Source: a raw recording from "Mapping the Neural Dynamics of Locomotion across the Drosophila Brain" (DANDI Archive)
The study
The authures image the whole brain of head-fixed adult female Drosophila for 30 min while each fly walks or rests on a tracked ball, to ask where activity relates to starting to walk, forward speed and turning.

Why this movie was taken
One fly of many (fly_100, 3-4 days old), spontaneous behaviour, no stimulus. All neurons express GCaMP6f (nSyb-Gal4; brighter is more calcium); myr::tdTomato is also in the genotype. Two-photon volumes, 1.9 per second; 152 frames, 0-80.33 s, from a stretch chosen for variable ball movement. Dorsal up, optic lobes at the sides; may be mirrored. Top left: raw fluorescence averaged through depth, not motion corrected, 1.99 µm pixels. Others: motion-corrected, high-pass filtered, z-scored, atlas-aligned activity in anterior (top right), middle (bottom left) and posterior (bottom right) slabs, smoothed in space and over 3 frames. Fine mottling is photon noise; single neurons are not resolved. Ball record (2 s means): near rest at 8-10, 16-20, 24-26, 46-48 and 64-68 s; forward speed 3 mm/s or more at 28-30, 48-56, 58-60, 68-72 and 76-78 s; turning above 100 degrees/s at 4-6, 20-24, 28-30, 32-34, 58-62 and 76-78 s.

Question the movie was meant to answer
Does brain activity change with walking, resting or turning, and if so where and when?

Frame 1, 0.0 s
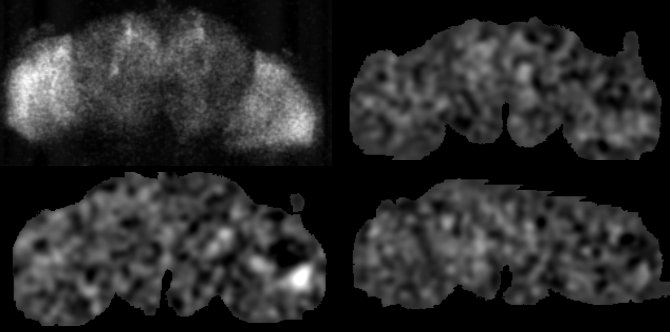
The fly's brain turns sensory input and internal state into walking commands, which descending neurons carry to leg circuits in the ventral nerve cord. The optic lobes flank a central brain that holds the mushroom bodies, central complex and premotor regions such as the lateral accessory lobes. Spiking and synaptic input let calcium into neurites, so pan-neuronal GCaMP6f reports pooled neuropil activity here, blurred over a second or two. In other fly recordings, walking raises activity across much of the brain compared with rest [PMC6395010], while turning adds left-right differences, including in the lateral accessory lobe [PMC10168698]. This recording asks whether one unstimulated fly shows the same.

The ball record puts the fly between clear rest and fast walking or turning, and pooled central calcium sits modestly above baseline in all three slabs, most in the posterior one. The strongest local signal is in one lateral optic lobe in the middle slab, where a focus lies beside a below-baseline patch, with weaker foci toward the central brain. That could be local visual activity, but a bright-dark pair near the brain's edge could also be residual motion. The raw optic lobes outshine the central brain, probably through baseline reporter level and optical access rather than greater activity; paired dorsal streaks are probably the mushroom bodies' vertical lobes.

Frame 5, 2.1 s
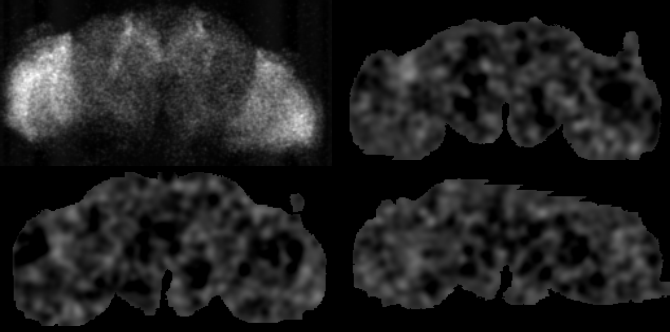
The central brain drops from a slightly raised state to a clearly low one within about two seconds, as the fly slows. Pooled calcium falls steadily in all three slabs from 0 to 2.1 s, most of the way to a low state, and raw central fluorescence falls with it, so this is a real loss of signal rather than a processing effect. The ball record goes from slow walking and turning (0.9 mm/s, 21 degrees/s) toward almost no forward movement (0.0 mm/s, 13 degrees/s), so waning motor drive, arousal or leg feedback could explain the fall, at a speed that GCaMP6f decay and the smoothing allow.

The optic lobe focus dies away too: it is still strong at 1.1 s, weak by 1.6 s and gone by 2.1 s, while the below-baseline patch beside it shrinks and breaks up. The weaker foci toward the central brain fade earlier. A brief local visual response ending with the movement is possible. But bright and dark partners receding together, with a new dark patch at the opposite optic lobe's edge, could also come from a small brain shift.

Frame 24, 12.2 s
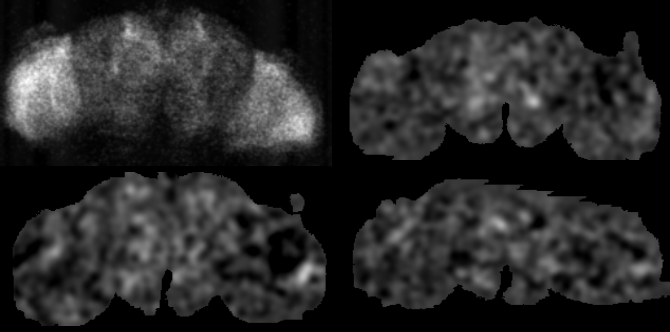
The brain's pooled activity now rises and falls roughly with behaviour. At 5.3 s, as the fly turns quickly, calcium is up modestly across much of the middle and posterior slabs, with foci in both optic lobes; the anterior slab follows by 6.4 s. All decline by 7.4 s and are low at 9.0 s, during rest, when both optic lobes fall well below baseline. By 12.2 s, after slow walking has resumed, the central brain has recovered in all three slabs. Raw central fluorescence follows the same course, so arousal and feedback from moving legs are likelier than a processing effect, although the brain jumps upward by about 5 µm at 8.5 s and one cycle cannot exclude motion. At 5.3 s the optic lobe foci lack strong dark partners, which fits visual or self-motion input better than shift; a bright-dark pair at 12.2 s again suggests motion.

One anterior ventromedial site behaves differently from its surroundings and from its partner across the midline. It is deeply below baseline during the fast turn at 4.8-5.3 s, while the opposite side is not; it then brightens by 6.4-6.9 s, stays near baseline through rest while the surrounding brain is low, and peaks at about 10.6-11.7 s as movement resumes. The opposite side catches up by 12.2 s. This probably reflects local activity near the antennal lobe or lateral accessory lobe; turn-related premotor suppression is possible, but turn direction is not given and a single event makes it a guess.

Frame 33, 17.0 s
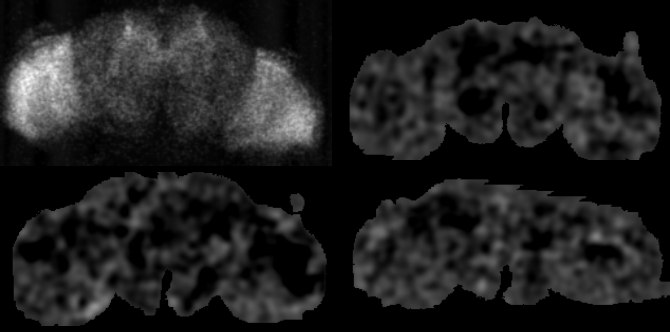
The central brain quiets again as the fly comes to rest, repeating the low state seen near 9 s. Pooled calcium is raised in all slabs at 12.8-13.3 s, while the fly turns at about 80 degrees/s, eases down by about 14.9 s as turning slows to 26 degrees/s, then falls more sharply from 16.0 to 17.0 s, as the ball record enters near rest. The posterior slab drops less. The decline therefore follows the slowing of the fly rather than preceding it unprompted, which fits loss of arousal, motor drive and leg feedback.

Ventromedial neuropil beside the midline in the middle slab brightens on one side at 13.8 s, has weaker foci on both sides at 14.9 s, and fades by 15.4 s, too briefly to assign a function. The anterior ventromedial region is raised on both sides at 12.8-13.8 s, during the turn, and dips below baseline by 17.0 s, so activity there is not a consistent feature of rest.

In the optic lobe, the below-baseline patch expands while its bright partner fades, so lower visual activity may add to any motion there.

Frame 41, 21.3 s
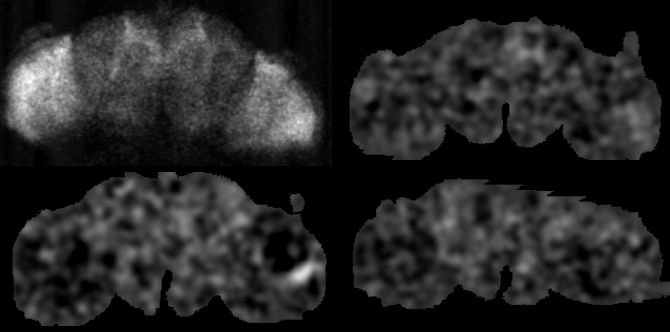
The central brain stays quiet through rest, then activates broadly as the fly begins to turn. Pooled calcium remains low to about 19.2 s, with only a slight recovery by 19.7 s. It climbs from 20.2 s, is still just below baseline at 20.7 s, and is above baseline on both sides of the middle and posterior slabs by 21.3 s, with the anterior slab only back at baseline. This coincides with fast turning listed from 20 s and is the clearest rest-to-movement match so far. Arousal, motor commands and leg feedback could all contribute, but smoothing and 2 s behaviour bins hide which came first. No clear left-right premotor difference appears.

The optic lobes lag: both are at their lowest around 20.2 s in the middle slab and recover only in part by 21.3 s, keeping below-baseline areas. One gains a sharp ventrolateral focus beside its dark patch. Raw fluorescence there also brightens at 20.7 s, so visual or self-motion input is possible, but the bright-dark pairing still suggests movement-linked brain shift.

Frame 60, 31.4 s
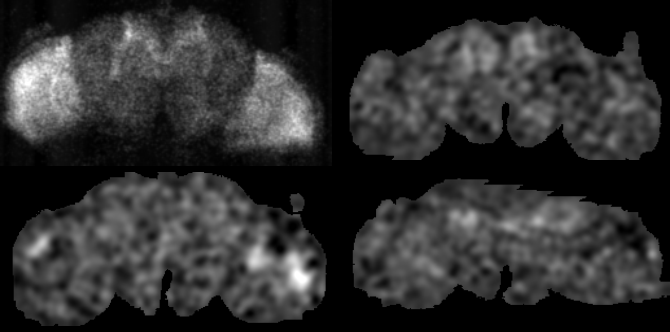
The central brain goes through another active-quiet-active cycle, its third low around a listed rest, which strengthens the link between pooled calcium and movement. Activity is highest at 22.9-23.9 s, late in the fast turn. It falls by 24.5-25.0 s as rest begins, is lowest at about 25.5-26.6 s, and recovers to above baseline by 27.7 s, when slow walking (1.3 mm/s) has resumed. It rises further by 29.8 s, during fast walking and turning, and is higher still at 31.4 s after a brief dip near 30.6 s. Dorsal neuropil stays raised on both sides at 31.4 s, in the anterior slab probably near the mushroom bodies' vertical lobes.

The anterior ventromedial site brightens more on one side at 22.9 s and darkens at 24.5 s. This could be turn-related premotor activity, but its earlier peak came as slow movement resumed.

One optic lobe's ventrolateral edge focus persists into rest and then fades; the brightness that appears there by about 30-31.4 s lies partly in tissue that had been dark until then. The raw lobe appears to move sideways by about 2 µm at 27-28 s, so brain shift probably accounts for part of this exchange, while rising visual or self-motion input could light the newly bright tissue. The opposite lobe's dorsolateral focus lacks a strong dark partner, so visual activity remains possible there.

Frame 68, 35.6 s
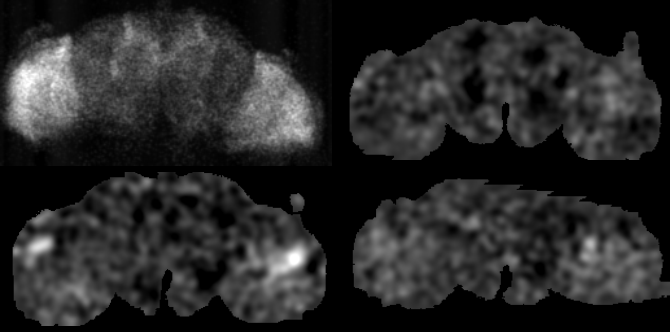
The central brain falls as the fly stops after a fast turn, while visual neuropil stays high for longer. At 31.9-32.5 s, around the start of the turn listed for 32-34 s, pooled calcium reaches its highest level so far on both sides, with a posterior dorsal band crossing the midline, perhaps near the protocerebral bridge. It eases but stays raised through the turn to 34.0 s, then drops to or below baseline in all three slabs by 35.6 s. The ball record is almost still by then (0.2 mm/s, 17 degrees/s at 34-36 s), so this low also accompanies a near stop, and falling motor drive, arousal or leg feedback can explain it.

One optic lobe's focus spreads toward the central brain by 33.0 s as its dark partner shrinks, then contracts after 35.1 s. The posterior slab gains a focus on that side from 32.5-33.0 s, which fades by 35.6 s. Involvement across depth makes visual or self-motion input more plausible than shift alone. The opposite lobe's focus also strengthens, but keeps a dark neighbour, so motion remains possible there.

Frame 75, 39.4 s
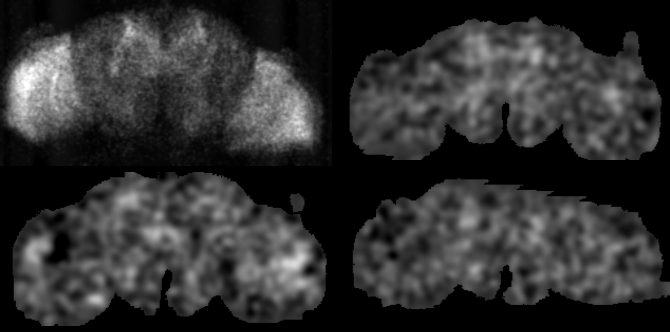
The central brain recovers as the fly walks again. Pooled calcium is at or below baseline at 36.2 s, fills in by 36.7-37.2 s, and rises well above baseline on both sides by 38.8-39.4 s, while the ball record gives 2.7 and then 2.8 mm/s with turning that grows from 45 to 99 degrees/s, just short of the listed fast bouts. The rise is clear dorsally in the anterior slab, probably near the mushroom bodies' vertical lobes, and near the midline in the middle slab, perhaps around the central complex; the posterior slab rises almost as much. Walking drive, arousal and leg feedback could all contribute, and the stop-then-walk sequence fits the earlier cycles.

Visual neuropil recovers too. Both middle-slab foci dim to about 36.2 s, a beat after the central fall, then strengthen by 37.2-37.8 s and grow somewhat more diffuse by 39.4 s; one lobe as a whole is brighter at 39.4 s than at 36.2 s. The posterior optic lobe focus fades by 36.7 s and partly returns. Delayed self-motion or arousal input is plausible, but one focus keeps a growing dark neighbour on its medial side, so brain shift probably still contributes there.

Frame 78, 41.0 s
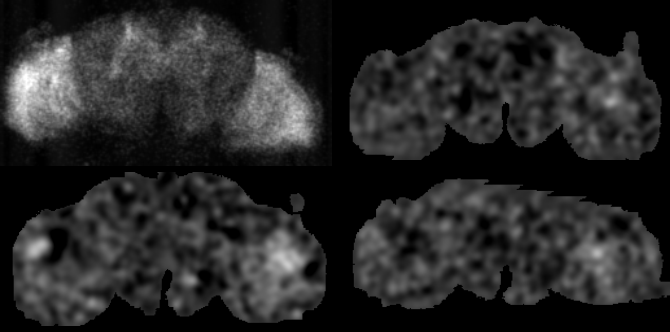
The central brain drops back into a low state as the fly stops again, while visual neuropil on one side stays active a little longer. Central calcium is still raised at 39.9 s, nears baseline by 40.4 s and is below it at 41.0 s. The fall is deepest dorsally on both sides of the anterior slab, probably near the mushroom bodies' vertical lobes, and extensive in the middle slab. The ball record falls from 2.8 mm/s and 99 degrees/s to 0.3 mm/s and 16 degrees/s across 40 s, so motor drive, arousal or leg feedback probably ended abruptly; the calcium drop is about as fast as GCaMP6f and the smoothing allow.

One optic lobe's middle-slab focus strengthens and broadens toward the central brain at 39.9-40.4 s, then eases, while the posterior slab brightens on that side. Involvement across depth favours visual or self-motion input that decays later than the central signal, although a dark lateral edge leaves some motion possible. The opposite lobe keeps its compact bright-dark pair, which still suggests shift.

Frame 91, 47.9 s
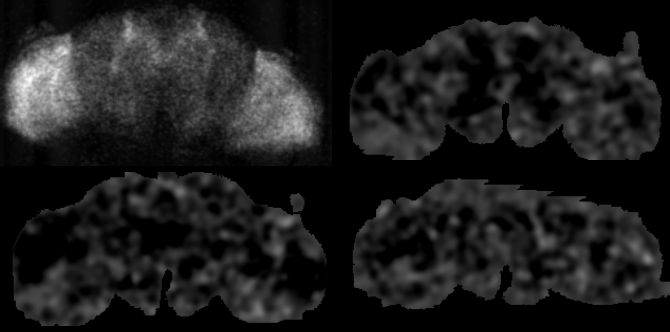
The whole brain goes quiet as the fly comes to rest, and visual neuropil falls with the central brain. Pooled calcium first stays low at 42.0 s, then rises on both sides from 43.1 s to a peak at 44.2 s, strongly in the anterior slab, with a midline focus in the middle slab, perhaps near the central complex. The ball record shows turning at about 87 degrees/s at 42-44 s and walking at 2.1 mm/s at 44-46 s, so the rise again goes with movement. Calcium is already falling at 45.2-45.8 s, before the listed rest, and is lowest at 47.9 s, late in that rest; the posterior slab drops less.

Both middle-slab optic lobe foci fade by 46.8 s, later than the central brain starts to fall, and dark areas spread widely through both lobes by 47.9 s. Raw fluorescence dims in both lobes as well. With no bright partners left, simple sideways shift explains this poorly. Loss of self-motion or arousal input is more likely, echoing the rest near 9 s, although a shift in depth could also dim both lobes.

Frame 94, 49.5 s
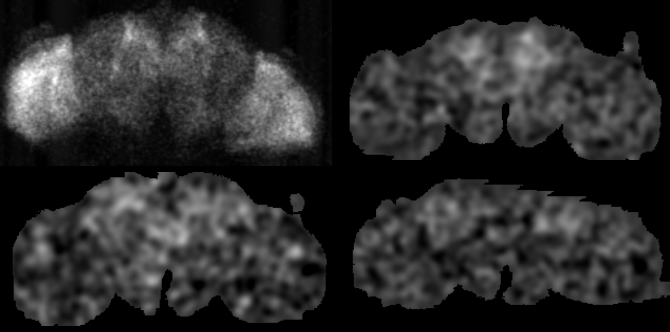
The central brain switches from rest to a broadly active state as fast forward walking begins, the sharpest such match so far and the first without fast turning listed. Pooled calcium is still low at 48.4 s, rises dorsally in the anterior and middle slabs by 48.9 s, and reaches the posterior dorsal brain on both sides by 49.5 s. The anterior rise is strongest in paired dorsal regions, probably near the mushroom bodies' vertical lobes; a middle-slab focus near the midline may include the central complex. Raw central fluorescence also brightens, which favours increased calcium over a processing effect. Walking drive, arousal and leg feedback could all contribute, but the smoothing hides which came first.

One side of the middle slab leads by about a frame, too little to infer steering. Both optic lobes lag: their dark areas persist at 48.9 s and largely fill by 49.5 s, without strong foci. Returning self-motion or arousal input is plausible, although a reversed depth shift could contribute.

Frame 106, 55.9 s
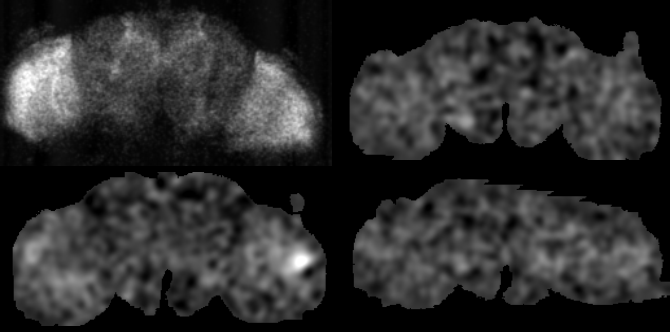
The central brain stays active through most of the walking bout, apart from one short dip. Pooled calcium falls back to about baseline in all three slabs at 50.5 s, although fast walking is listed until 56 s, but it never reaches the resting low. It recovers by 51.6 s and is as high at 51.6-52.7 s as in the surge near 49 s, or higher, just before and during the fastest walking (4.9 mm/s at 52-54 s). It stays raised to 55.3 s and eases to about baseline, lower dorsally, at 55.9 s as the bout ends. The dip lasts about a second; uneven stepping within the 2 s bins or a lapse in arousal could explain it. Raw central fluorescence dips too while the brain stays in place, so sideways motion does not explain it. A middle-slab midline focus, perhaps in the central complex, returns at 51.6-52.7 s near its 49.5 s position and then fades.

Visual neuropil builds more slowly. One lobe brightens by 52.7 s, both have foci by 54.8 s, and both are broadly raised at 55.9 s, when the central brain has already eased. Delayed visual, self-motion or arousal input is plausible, but the brightest focus has a dark lateral edge, so shift may sharpen it.

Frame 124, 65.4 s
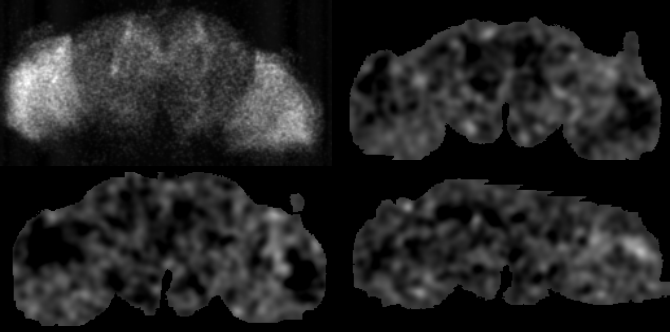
The central brain completes another quiet-active-quiet cycle that tracks movement: pooled calcium is below baseline at 57.5 s, when the ball record shows no forward walking, rises in the anterior and middle slabs by 58.5-59.1 s as fast walking and turning resume, and includes the posterior slab by 60.1-60.6 s. It eases from 62.2 s as walking stops, holds near baseline to about 63.8 s while the fly still turns at 96 degrees/s, and is low in all slabs at 65.4 s, the fifth listed rest. Paired anterior dorsal regions, probably near the mushroom bodies' vertical lobes, rise again, supporting a shared motor, arousal or leg-feedback drive. Central activation is largely bilateral, so turning direction is not evident.

One optic lobe's focus is already strong before the turn and enlarges through 60.6 s, then becomes diffuse but stays well above baseline to 64.4 s, outlasting the central signal. Self-motion input could enlarge it but would not explain its start. It then falls within about a second, and lateral parts of both lobes darken in the anterior and middle slabs, while the posterior slab stays raised on one side at 65.4 s. Lost visual or arousal input may contribute, but the brain also jumps by about 3 µm at 64.4 s, so shift probably adds to this opposition across depth.

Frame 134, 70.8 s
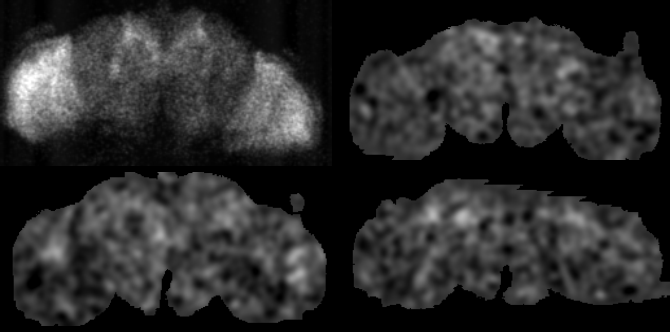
The brain moves from deep quiet to broad activity as the fly goes from rest to fast forward walking, the second such match without fast turning listed. Pooled calcium stays low through rest and is still low in all slabs at 68.1 s. The anterior and middle central brain return to about baseline by 69.2-69.7 s, the posterior slab follows about half a second later, and all three are raised by 70.8 s. This rise takes about 3 s, against 1 s for the surge near 49 s, so walking drive, arousal and leg feedback may be building up. The posterior slab's dorsal foci are stronger on one side; without a listed turn, this is not evidence for steering.

Visual neuropil darkens further during rest, most widely at 67.0-68.6 s, then recovers later than the central brain and has foci in both lobes by 70.8 s. The posterior lobe's brightness also fades during rest, so visual neuropil is then low at all three depths. Lost, then returning, self-motion or arousal input is plausible. The brain makes brief vertical jumps of 4-5 µm at 66.5-67.0 s, but the darkness outlasts them, so motion explains only part of it.

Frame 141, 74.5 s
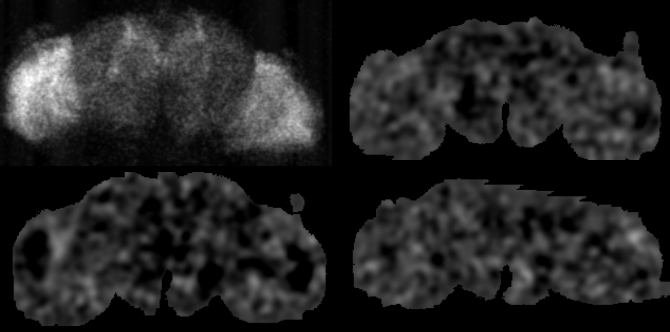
The central brain stays active to the end of the fast walk, then falls quiet as the fly slows. Pooled calcium peaks at 71.8 s, remains raised on both sides to 72.4 s, drops to or below baseline in the anterior and middle slabs by 73.4 s, and is low by 74.5 s; the posterior slab falls later and less. The ball record drops from 3.7 to 0.8 mm/s across 72 s, so reduced walking drive, arousal or leg feedback can explain this. A middle-slab midline region, perhaps including the central complex, peaks at 71.3-71.8 s; as in the earlier bouts, it rises with the rest of the central brain but more strongly, so it looks like part of the shared signal rather than a separate one.

Visual neuropil again lags. One lobe's lateral focus strengthens through 72.4 s and the opposite lobe's persists to 73.9 s, after the central fall. Their dark partners are weak at 71.8-72.4 s, favouring self-motion or visual input over shift. By 74.5 s, the lateral parts of both lobes are deeply dark in the middle slab, while the anterior lobes stay near baseline, so lost input may combine with a depth shift.

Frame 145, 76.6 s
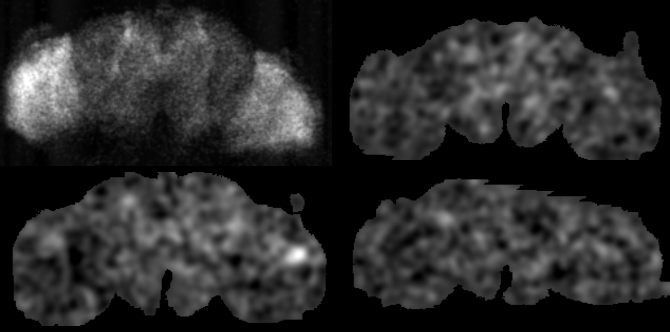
The central brain moves from quiet to broad activity as fast walking and turning resume, repeating the matches near 20, 49 and 69 s. Pooled calcium is low at 75.0 s, only partly recovered at 75.5 s, then rises on both sides of the anterior and middle slabs by 76.1-76.6 s; the posterior slab starts about half a second later and rises nearly as far as the anterior one. Fast movement is listed from 76 s, so motor drive, arousal and leg feedback could all contribute, and smoothing again hides which came first. Anterior ventromedial neuropil, darker on one side at 74.5-75.0 s, is raised on both sides by 76.6 s, so no lasting steering asymmetry is evident.

The two optic lobes now differ. One lobe's dark lateral area gives way to a focus at 76.1 s that becomes intense by 76.6 s, close behind the central rise, while the opposite lobe stays subdued and lags as before. Turn-related self-motion input could be one-sided, and the focus lacks a strong dark neighbour, but opposite changes at the two lobes also fit a sideways brain shift.

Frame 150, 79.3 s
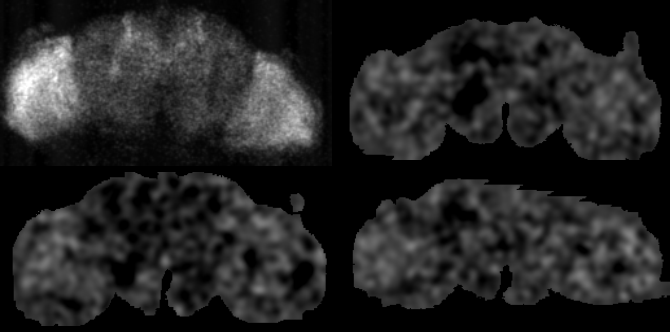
The central brain stays active through the fast walk and turn, then goes quiet as they end, much as it did after the turn near 34 s. Pooled calcium remains raised on both sides to 77.7 s, eases by 78.2 s and is low in the anterior and middle slabs by 79.3 s; the posterior slab falls mainly in one dorsal region. Falling motor drive, arousal or leg feedback could explain this. Anterior ventromedial neuropil darkens much more on one side from 78.7 s, but after the listed turn, so a steering role remains a guess.

Visual neuropil again separates from the central brain. The opposite lobe brightens by 77.7 s, and lateral tissue stays near or above baseline in all slabs at 79.3 s, consistent with lingering visual or self-motion input. The intense focus at 76.6 s, however, vanishes within one frame and a dark patch grows beside its site, too fast for smoothed GCaMP6f decay alone; brain shift now explains it better than turn-related input.

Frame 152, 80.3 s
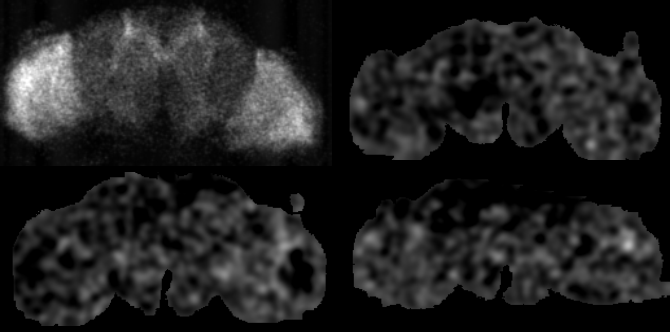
The central brain stays quiet to the end, with the ball record slow (0.4 mm/s, 34 degrees/s), and the low state reaches the posterior slab, where dorsal neuropil darkens from 79.8 s and is deeply low along its edge by 80.3 s. The middle slab partly recovers ventrally. Waning motor drive or arousal could contribute, but the dorsal darkening hugs the brain's edge, and the raw brain jumps upward by about 5 µm in the last frame, so a shift in position probably produces much of that edge. Anterior ventromedial neuropil stays dark on one side, well after the turn, so it still gives no evidence for steering.

One optic lobe loses its lingering brightness by 79.8 s, consistent with fading input. The other keeps a large dark lateral patch with a brighter medial border, favouring shift.

Overall, pooled central activity in this fly follows movement closely: it is low at rest and in near stops, and rises on both sides when the fly walks or turns, with forward speed and turning together accounting for about three quarters of its variation in the anterior and middle slabs. It does not reveal turn direction. Visual neuropil follows more loosely and about a second later, and motion limits its interpretation.

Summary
The fly's brain combines sensory input and internal state into commands that descending neurons carry to leg circuits, while moving legs and self-motion send signals back. GCaMP6f pools this activity across neuropil. Over 80 s, the central brain alternated between quiet and broadly active states, mostly on both sides together, and this followed movement closely. It was low around all five listed rests (about 9, 17-19, 25-26.6, 47.9 and 65-68 s) and also when the fly nearly stopped or slowed near 2, 35, 41, 57, 74.5 and 79 s. It rose with walking or turning at 21, 28-30, 39, 44, 49, 59, 69-71 and 76 s. Forward speed and turning together explained about three quarters of its 2 s variation in the anterior and middle slabs and nearly 60% in the posterior slab. Exceptions were brief, such as a one-second dip to baseline at 50.5 s during fast walking. Raw central fluorescence, about 11% higher in fast movement than at rest, followed the same rhythm. Arousal, motor drive and leg feedback are all plausible causes. Visual neuropil followed more loosely, about 0.5-1 s later, and some bright-dark pairs there probably reflect brain shift.

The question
Yes, for the central brain. Walking, turning and resting are accompanied by different pooled activity: rest lows (47.9 s, 65.4-68.1 s) give way to bilateral rises at 49.5 and 70.8 s as forward walking begins, and at 21.3 s as turning begins. Dorsal regions probably near the mushroom bodies' vertical lobes and a midline region of the middle slab take part strongly; the posterior slab often changes later or less. Four other flies show the same central relation to speed and turning, and other recordings find brain-wide increases with walking, mostly starting at or after its onset [PMC10168698]. Turning brings no consistent left-right premotor difference here, and turn direction was not given. Two-second behaviour bins and smoothing hide whether brain or legs lead. Brief vertical brain jumps of up to about 5 µm, mostly in rest or slow movement, do not explain the central rhythm, but shift in depth cannot be excluded and motion remains a confound in the optic lobes.

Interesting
1. Central activity reached its surge level at walking onset near 49 s, dipped to baseline at 50.5 s while fast walking was still listed, then returned and was high at 51.6-52.7 s, around the fastest walking (4.9 mm/s). The dip could be a short pause or uneven stepping hidden in the 2 s bins, or a lapse in arousal. Confidence that the dip is real is moderate, since raw fluorescence dips too and the brain stays in place; its cause is open. Frame-rate ball data would test it.

2. A middle-slab midline region rose with almost every central activation (for example at 23.4, 32.5, 39.4, 49.5, 52.1 and 71.8 s), more strongly than its surroundings. It could be central complex activity tied to locomotor state, or simply a strongly modulated part of the shared signal. Confidence in the structure is low; central-complex-specific GCaMP lines would test it.

3. Visual neuropil lagged the central brain by about 0.5-1 s and stayed raised after central activity fell near 35, 56 and 72-74 s. A similar lag of about half a second appears in the four other flies and, here, in raw fluorescence, which suggests separate or slower self-motion, visual or arousal input rather than shift alone. Confidence in the lag is moderate; its source is unknown. Imaging the optic lobes in darkness, with tdTomato correction for motion and depth, would separate visual input from movement-related input and shift.

